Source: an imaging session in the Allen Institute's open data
# One picture in eight lets VIP cells keep firing

Seventeen VIP interneurons in a patch of mouse primary visual cortex spent most of an hour nearly quiet, although the mouse was running hard and running is supposed to excite them. Every minute or two they lit up together for about ten seconds. The main trigger was which of eight photographs was being flashed on the screen. Fifteen of the 17 cells favoured the same one.

Yet that photograph did not excite them in the usual way. Each flash of it cut their activity by more than half, and they fired most late in the blank intervals. What set it apart was that it never shut them down, and that they came back sooner. In this one session in one mouse, VIP activity is best described as recovery from a suppression whose depth and duration depend on the picture.

## The circuit and the experiment

VIP cells are inhibitory neurons named for the vasoactive intestinal peptide they make. They inhibit somatostatin interneurons, which inhibit pyramidal cells and also inhibit the VIP cells in return. An active VIP population is therefore thought to raise the gain of the local cortex. Other work shows that VIP cells favour faint stimuli and are suppressed by high contrast (Millman and colleagues, eLife, 2020). In the task used here, novel pictures drive them, whereas highly familiar pictures suppress them and leave them ramping up between flashes (Garrett and colleagues, eLife, 2020).

These cells lay 175 µm deep, in layer 2/3 of an adult male mouse, and were imaged 31 times a second with the calcium indicator GCaMP6f. A picture appeared for 0.25 s, followed by 0.5 s of grey. It repeated for a run lasting typically 9 s, then changed, and licking after a change earned water. On 172 occasions a flash was left out. Five minutes of blank grey preceded and followed the hour-long task, and a film ended the session. Stray light from the screen confirmed the stimulus times to within one imaging frame.

The pictures were fairly new. The mouse had been trained on a different set and had met these in only three earlier sessions. It caught 50 of 66 changes in the first 20 minutes, then only 2 of the remaining 229. It did not become drowsy: it ran for 93% of the task, averaging 38 cm/s, and its pupil widened by 22%.

Two measures appear below. Fluorescence (ΔF/F) is the percentage rise above a cell's resting brightness, and it lingers after firing. "Activity" is the summed size of inferred calcium events, about 70% of it from four bright cells. It follows timing more closely but exaggerates ratios, and is scaled so that the population's average over the task is 1. Pictures are numbered from most to least VIP fluorescence. Error bars and bands around curves are standard errors.

## 1. Nearly all the cells share a favourite picture

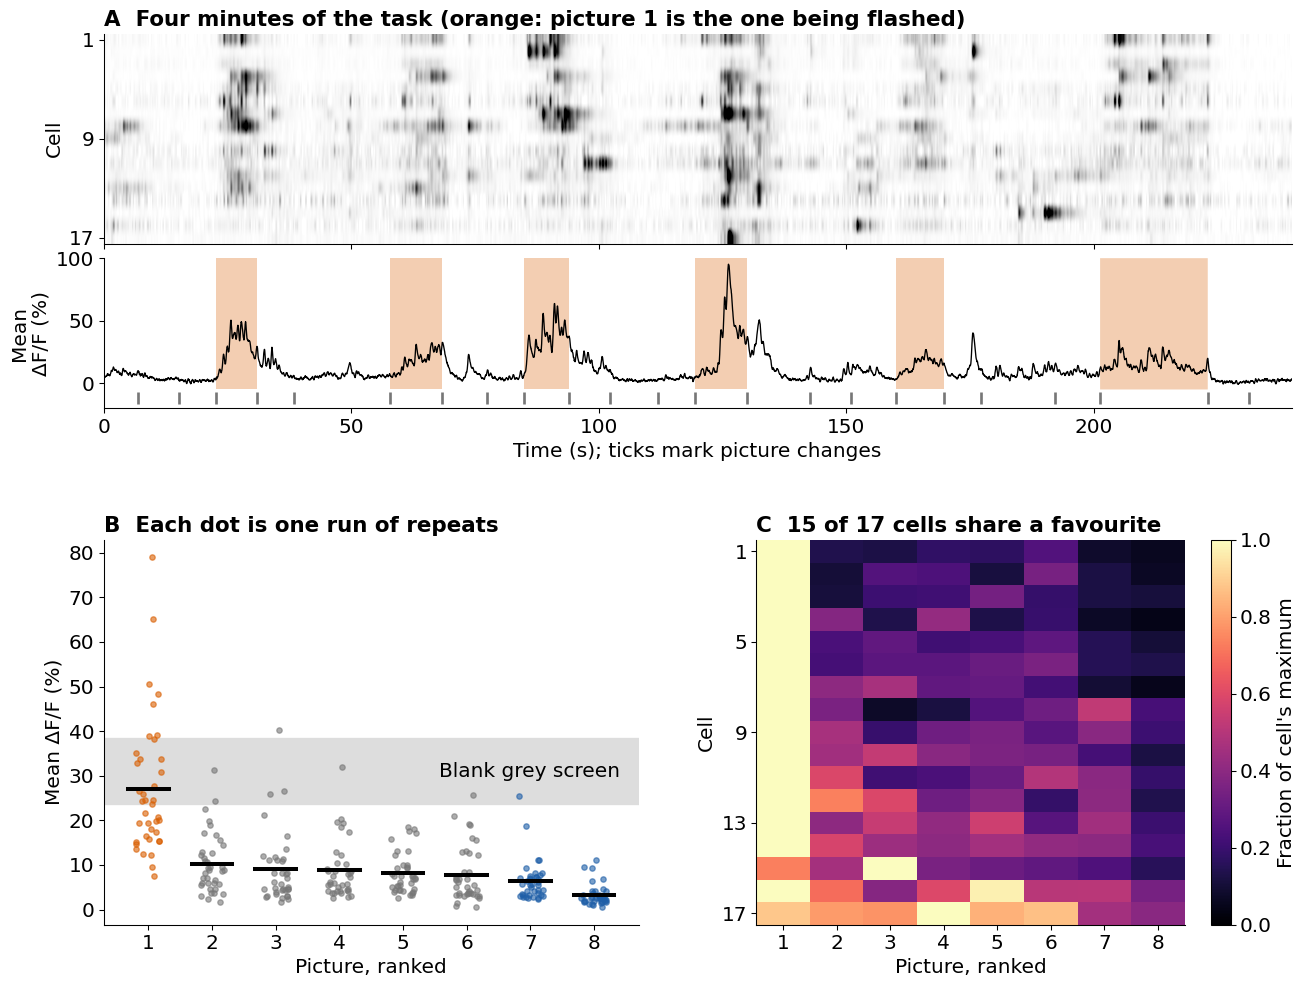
During runs of picture 1, the cells averaged 27% above rest (panel A shows a stretch rich in such runs). That lies between the levels of the two blank-screen periods (grey band in panel B). Pictures 2 to 7 gave 6–10%. Picture 8 gave 3%, close to silence, and was the weakest picture for 14 of the 17 cells. Picture 1 occupied 12% of the task but hosted 19 of the 41 large population bursts, those exceeding 50% above rest. Across 301 runs, picture identity accounted for 44% of the variance in population fluorescence, where shuffled labels rarely reached 5%.

The preference was stable. Picture 1 led in each third of the task, both while the mouse worked and after it quit, and 14 or 15 cells favoured it in each half of the session taken separately. Running speed, gaze position and brain motion did not differ reliably between pictures. Pupil size differed slightly, but allowing for all four left the contrast at 27% against 3%. The agreement was not simply shared background glow: subtracting the surrounding tissue's signal in full left 14 cells favouring picture 1.

Beneath the shared favourite, cells had tastes of their own. Across the other seven pictures, a cell's profile in one half of the runs matched its own profile in the other half (median correlation 0.85) far better than it matched other cells' (0.29).

A likely explanation is that neighbouring VIP cells receive a common, pooled input reflecting what falls on their part of the visual field, with smaller private inputs on top. Given their known liking for faint stimuli, picture 1 may present a low-contrast region to this patch. That is a guess, since neither the pictures nor the cells' receptive fields were available.

## 2. Even the favourite suppresses the cells while it is on

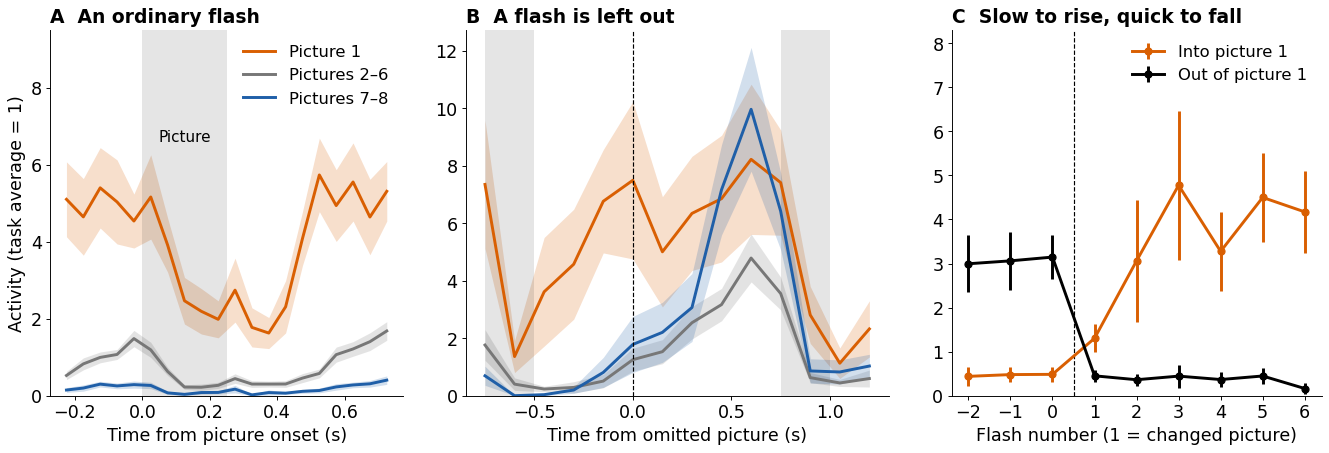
Activity began to fall within 0.1 s of picture onset and stayed low until about 0.2 s after the picture had gone (panel A). It was 65% lower in that stretch than late in the grey gap, a difference that was reliable in 14 of the 17 cells. The other three showed no clear rhythm in their activity.

Picture 1 followed the same pattern from a higher level. Activity dropped from 5.1 to 2.1 with each flash, then returned abruptly and was fully restored about 0.3 s after the picture ended. After pictures 2 to 6 it crept from 0.3 to 1.1 and was still climbing when the next flash arrived. After pictures 7 and 8 it rose only from 0.1 to 0.3.

Picture 1 thus led throughout the cycle, by about eightfold in the trough and sixfold late in the gap. Even at their most suppressed, the cells were more active with this picture than they were late in the gap with any other. Because the difference persisted while the screen showed identical grey, these cells carry a short-lived trace of what has just been seen.

Suppression followed by a ramp is the pattern reported for long-familiar pictures, here present by the fourth session with a new set. Two cells brightened briefly at picture onset, but only one cell, for one picture, ended the flash reliably brighter than it began. Without the earlier sessions there is no telling whether these cells were more strongly driven when the pictures were new.

The probable mechanism is that each flash recruits somatostatin cells, which silence VIP cells, and that this inhibition or an accompanying loss of excitation outlasts the picture. Somatostatin cells were not recorded.

## 3. A missing flash reveals what the suppressive pictures were hiding

An omission stretches the grey gap from 0.5 to 1.25 s, and all 17 cells used the extra time. Population activity climbed from 1.6 at the point when the picture was due to 5.8 just before the next one, with no obvious step at the moment of omission. The next flash cut it by 87%. The climb needed no change in running, and it occurred both before and after the mouse quit. It varied greatly between trials: 42% of omissions produced a rise beyond the 95th percentile of ordinary flashes.

The ranking of the pictures by activity did not survive the longer gap (panel B). After picture 1, the cells had already recovered and gained little, going from 6.6 to 8.2 (23 omissions). After pictures 2 to 6 they went from 0.8 to 4.3 (111 omissions). After pictures 7 and 8, which normally kept them quietest, they went from 1.1 to 9.1 (38 omissions). That matches picture 1 and is about twice the level after the middling pictures (p = 0.002, although this grouping was chosen after seeing the data). Fluorescence, which carries over earlier firing, still ended highest after picture 1, but it too rose most after pictures 7 and 8: by 19 points, against 11 after the middling ones.

The "worst" pictures therefore postpone VIP activity without reducing what the cells can eventually reach. Because the rise was no larger when the favourite went missing, it looks little like a signal that a preferred stimulus has failed to arrive. Electrical recordings in this task likewise found that visual cortical neurons ramp through omissions without interruption (Nitzan and Buzsáki, Science Advances, 2025).

Passive recovery alone would not explain the overshoot after pictures 7 and 8. One possibility is a rebound that grows with the depth of suppression. Another is a slow response to local brightening, since these two pictures dimmed the stray screen light most, so that grey may have followed them as a step up in light.

## 4. The active state builds over several flashes and ends in one

When picture 1 replaced another picture, mean activity rose from 0.5 to 1.3 over the first flash and gap, 3.1 over the second and 4.8 over the third, then held near 4 (panel C). Two huge bursts supplied half of that early peak. A typical run took three to five flashes to build, and longer if the mouse stopped to drink. The first cycle was weaker than the later ones in 32 of 38 runs. When another picture replaced picture 1, activity fell from 3.1 to 0.45 within a single cycle.

Repetition thus increased VIP activity, and the changed picture, the one event that mattered for the task, brought a dip. Drinking cannot explain this, because it persisted after the mouse had quit, when the first cycle of a run held half the activity of later repeats. Most of that effect came from picture 1. For the other seven pictures the dip was about a third and not statistically secure.

A changed picture probably meets unadapted excitatory cells and so recruits more inhibition, which then weakens with repetition. Mutual inhibition could amplify the process, as recovering VIP cells suppress their own suppressors. Lingering suppression from the previous picture would also slow the rise, and a calcium indicator that under-reports sparse firing may exaggerate it.

## 5. A blank screen frees the cells, and faster running does not help

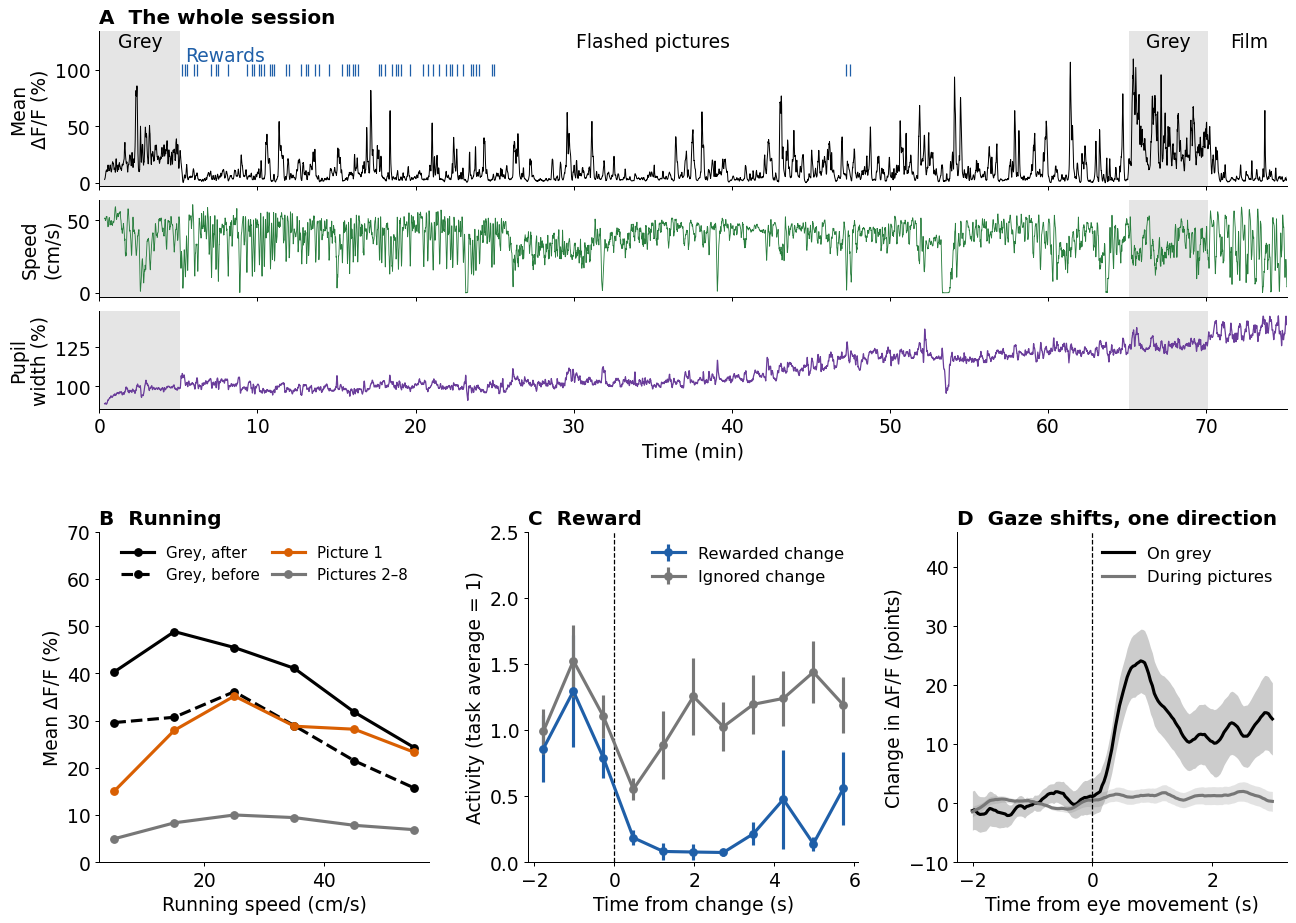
On blank grey, fluorescence averaged 24% before the task and 38% after it, against 11% during the task (panel A). It fell from 25% to 7% within ten seconds of the first flash, a stretch that also included the first drink. The closing film brought it down to 8%, lowering all 17 cells, even though the pupil was then at its widest. Picture 1 roughly restored the blank-screen level.

Release at the end of the task, which happened to close on picture 1, was not immediate. The cells held at about 17% for nine seconds after the flashes stopped. They then surged to 75% for half a minute, just after a large gaze shift, as the mouse slowed and its pupil widened. This happened only once, but it suggests that removing pictures permits activity while something else supplies the drive.

That drive did not grow with running speed. VIP cells viewing grey are known to correlate positively with running (mean 0.27 in Dipoppa and colleagues, Neuron, 2018). Here single cells averaged about −0.2, and the population correlation was negative in both grey periods, at −0.40 and −0.26. Fluorescence was highest at 10–30 cm/s and lower above 40 cm/s: 34% against 19% before the task, and 47% against 29% after it (panel B). Fourteen cells showed this in each period. It exceeded time-shifted controls and survived allowing for pupil size and eye movements. A shift of focus with speed is an unlikely cause, since the same comparison changed fluorescence by only 3 points when picture 8 held the cells quiet.

The usual positive relation did appear weakly while the mouse was working (correlation 0.13), when stopping often meant drinking. Because this mouse was almost never at rest, the result does not contradict the classic contrast between sitting and running. It hints that the benefit of running peaks at moderate speed. Perhaps a steady sprint is a more automatic state than stop-and-go movement, with less neuromodulatory drive.

## 6. The cells fall silent when the mouse stops to drink

After the 50 changes the mouse caught in its working period, activity fell by 92%, from 0.99 to 0.08, between 0.75 and 3 s after the change (panel C). Mean fluorescence dropped in all 17 cells, and none showed a rise after water arrived. Over the same interval, the 227 changes it later ignored brought a fall of only 14%.

The mouse braked from 49 to 6 cm/s to drink, and slowing explains part of the silence. It probably does not explain all of it. In the same 20 minutes, activity was 0.8 during running, 0.3 during unrewarded slowdowns and 0.08 during rewarded ones. Rewarded stops lasted three times as long, involved five times as many licks and always followed a picture change, so the water itself cannot be singled out as the cause.

This contrasts with the cortex-wide activation of VIP cells by reward seen while mice first learn an auditory task (Szadai and colleagues, eLife, 2022). Here the reward was routine and pictures kept flashing throughout. A plausible reading is that drinking withdraws the cells' background excitation while visual suppression continues.

## 7. A shared fluctuation sets the size of each burst

Pictures determined when the cells could be active more than how active they became. Individual runs of picture 1 ranged from under 10% to nearly 80% above rest. In held-out stretches of the task, picture identity predicted about 24% of the flash-to-flash variance in population fluorescence, pupil size 4% and running 1–2%. Everything measured, taken together, predicted 32%.

Much of the remainder was shared between cells. With background glow subtracted and pictures, running and pupil accounted for, all 136 pairs were still positively correlated, averaging 0.29 where time-shifted traces gave zero. Pairs within 100 µm averaged 0.35 and pairs more than 250 µm apart 0.26 (p = 0.02 for the trend with distance). This suggests an input spanning the whole 400 µm patch plus a weaker local one, although coupling among the VIP cells themselves could contribute.

Arousal is probably part of the shared drive. Moment-to-moment pupil size correlated positively with all 17 cells during the task. The population correlation was 0.14 while the mouse worked, 0.23 after it quit, 0.31 during picture 1 and 0.45 on the final grey screen. The first grey screen, at a statistically unreliable 0.18, did not fit this trend.

Eye movements hinted at the same dependence on what was on the screen (panel D). On grey, 18 of 20 rapid horizontal gaze shifts in one direction were followed by a rise, carried mostly by four cells and peaking 24 points higher after 0.8 s. The mouse braked during these shifts, but braking without a shift produced nothing. During the pictures, 118 same-direction shifts raised fluorescence by under 2 points. The observation is tentative: it comes almost wholly from the last grey period, and shifts in the opposite direction were followed by a rise in the first grey period but not the last. It could reflect a movement-related signal or simply the edge of the screen sweeping across the retina.

## What this suggests about the circuit

The simplest account gives these VIP cells two main inputs. One is a fluctuating, widely shared excitation, partly tied to arousal. The other is a visual suppression that arrives within a tenth of a second and lasts from about a fifth of a second to most of a second beyond the picture. Its depth and duration both depend on the picture's content. At the task's rhythm, seven pictures renew a deep suppression before it has worn off, while one suppresses only partly and briefly. A single process could then underlie the picture preference, the ramp between flashes and most of the omission response.

This account is incomplete, because it does not explain the overshoot after the most suppressive pictures. Nor is it settled whether picture 1 merely suppresses less or also adds excitation. During fast running it yielded more inferred activity than blank grey did (3.4 against 1.8), but similar fluorescence (25%, against 19% and 29% in the two grey periods).

The limits are those of 17 cells in one small patch. Cells had to be active to be detected, and calcium imaging can miss sparse spikes, so "silence" means no detectable bursts. Resting brightness drifted by up to about 40% in individual cells, so the higher activity late in the session cannot safely be credited to disengagement. A patch viewing another part of the screen might well favour another picture. If so, VIP disinhibition would form a map across the cortex, returning first wherever the last scene suppressed it least. That remains a prediction for wider recordings.

